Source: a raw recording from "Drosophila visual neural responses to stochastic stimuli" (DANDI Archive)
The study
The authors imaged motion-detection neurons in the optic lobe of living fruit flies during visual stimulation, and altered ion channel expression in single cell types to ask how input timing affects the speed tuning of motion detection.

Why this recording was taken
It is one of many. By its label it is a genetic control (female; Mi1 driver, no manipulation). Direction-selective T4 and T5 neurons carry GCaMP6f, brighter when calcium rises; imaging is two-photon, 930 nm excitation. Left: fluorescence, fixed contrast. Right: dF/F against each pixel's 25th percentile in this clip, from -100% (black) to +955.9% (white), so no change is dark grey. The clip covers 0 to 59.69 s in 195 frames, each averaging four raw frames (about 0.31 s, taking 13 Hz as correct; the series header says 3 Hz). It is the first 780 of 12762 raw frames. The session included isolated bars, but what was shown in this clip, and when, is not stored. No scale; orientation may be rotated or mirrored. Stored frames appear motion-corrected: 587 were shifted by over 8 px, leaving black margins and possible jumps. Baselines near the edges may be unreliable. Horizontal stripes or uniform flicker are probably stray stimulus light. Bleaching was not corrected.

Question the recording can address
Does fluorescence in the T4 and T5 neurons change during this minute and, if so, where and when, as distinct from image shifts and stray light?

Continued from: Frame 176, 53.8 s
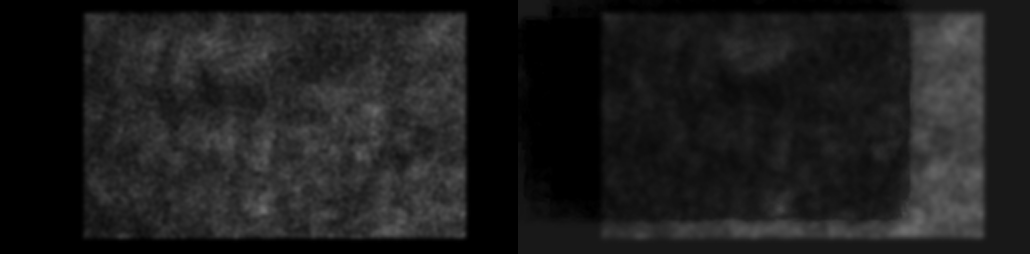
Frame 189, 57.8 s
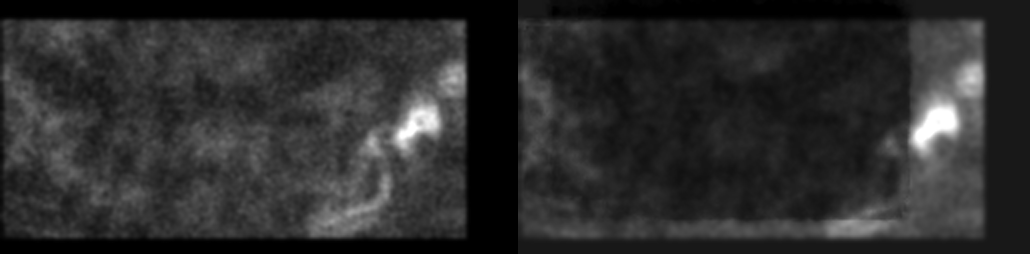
T4 and T5 neurites end the lull with a strong local response, probably calcium entry into a few neighbouring columns or terminals. The tissue is plain at this site through 56.0 s. A granular cluster then appears at 56.6 s, enlarges by 57.2 s and is intense by 57.8 s, with a smaller neighbour farther along the same oblique line. The main cluster stays nearly in place despite large offset changes, so sideways slip does not explain its rise. Most of its dF/F is unreliable, but its raw rise is clear.

A thin, curved process beside the cluster is faint at 57.2 s and distinct by 57.8 s. It could be a calcium-loaded neurite of the same cell or a neighbour, but its sharpening also suits a depth shift.

Across the field, an oblique band is visible at 55.1 and 56.0 s. Its onset is unknown because its site was masked before. It is brightest near the tissue edge at 56.0 s, and at 57.8 s it is granular again and no weaker overall than at 55.1 s. Clearance is therefore not shown, and its changing form may reflect focus as much as calcium.

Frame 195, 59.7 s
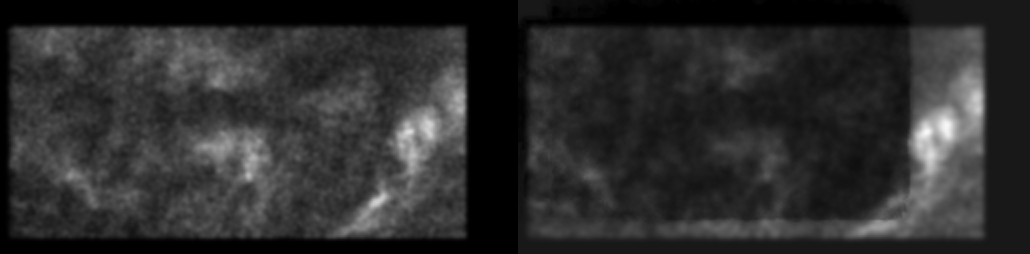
T4 and T5 neurites begin to clear calcium from the strong cluster while an interior group probably loads a modest amount. The cluster stays intense through 59.1 s, resolves into two granular lobes, and by 59.7 s its rise above baseline has fallen by about two-fifths, leaving it still bright. Sharper and blurrier views alternate, so depth movement is present, but each view is dimmer at the end than before. With margins nearly steady, this favours calcium extrusion.

An interior arch, at a different site from the one at 47.4 s, builds from a faint spot at 58.2 s and persists to the end, a small rise on a reliable baseline. A patch nearby rises by 58.8 s and partly fades, perhaps another weak response. The curved process gives way to a straight streak that sharpens and blurs with the alternating views, so changing focus explains it better than calcium loading.

Over the minute, T4 and T5 respond in local groups and in four waves that cross the tissue, at 11.7 to 13.5, 24.3 to 25.8, 33.8 to 35.7 and 46.2 to 48.0 s. The first two run one way and the last two the other, as bars or edges moving in opposite directions would produce. Stimulus identity, preferred direction and pathway remain unassigned.

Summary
T4 and T5 neurons compute motion direction locally. From other work, each compares delayed and undelayed inputs from neighbouring points in visual space, and the matching motion depolarises it and admits calcium, which GCaMP6f reports. Here the neurites start dim and mottled (0.0 s), then respond in local bouts and in four waves separated by lulls. Separate sites brighten at 8.0 to 10.2 s. Calcium then crosses nearly the whole imaged width at 11.7 to 13.5 s, and again in the same direction at 24.3 to 25.8 s. Two further waves run the opposite way, at 33.8 to 35.7 s and 46.2 to 48.0 s, each ending in an oblique band at the tissue edge. Within each wave, groups load ahead as those behind clear. Slower or local responses fall between: two clusters at 28.9 to 31.1 s, paired lobes near 37 to 38 s, paired clusters near 50.5 s, a brief focus at 52.9 s, and a strong cluster from 56.6 s that is still bright at 59.7 s.

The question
Yes. Fluorescence in T4 and T5 neurites changes, locally and within about a second, and four times in an ordered wave. Each wave covers almost the full width in about two seconds while the quiet texture of the neuropil stays within a few percent of that width, so image shift does not explain it. Other control flies in this set, with different brain movement, are also active at about these times, with the same direction for the first pair and the reverse for the second. That makes stimulus-driven calcium much likelier than movement. Stray light would not pick out travelling clusters, and the darkest tissue here shows no sustained light step. Depth movement may still shape individual patches. The correction re-anchors the image sideways at 30.8 s by about a fifth of its width, so positions before and after are not directly comparable and dF/F near that edge is unreliable. Stimulus, preferred direction and pathway cannot be assigned.

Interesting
1. Two waves one way and two the other, with same-direction waves starting about 12 to 13 s apart, suggest bars or edges crossing in opposite directions. In two other flies background light is higher between the members of each pair, so the first and third waves might follow brightening (T4) and the others dimming (T5). Confident of the waves, low confidence in the pathways. Test: align to stimulus records, and image T4 and T5 separately.

2. One group near the tissue edge loads at 8.3 to 8.9, 33.5, 37 to 38, 50.5 and 57.8 to 59.1 s, once the 30.8 s re-anchoring is allowed for. Its strong onsets near 8, 33 and 57 s are about 24 to 25 s apart, which suggests repeated stimulus onsets rather than spontaneous activity. Controls elsewhere show that T4 and T5 hardly respond to full-field flashes (PMC13211874), so a local stimulus is likelier. Moderate confidence. Test: map receptive fields with repeated bars.

3. Focus probably changes in bouts, with sharp and blurred views alternating at 58 to 59 s. The fly may be moving; in a larger fly, octopamine alters the responses of a motion-sensitive neuron (PMC4443275). Confident of the movement, speculative about behaviour. Test: film the fly alongside imaging, then block octopamine release.

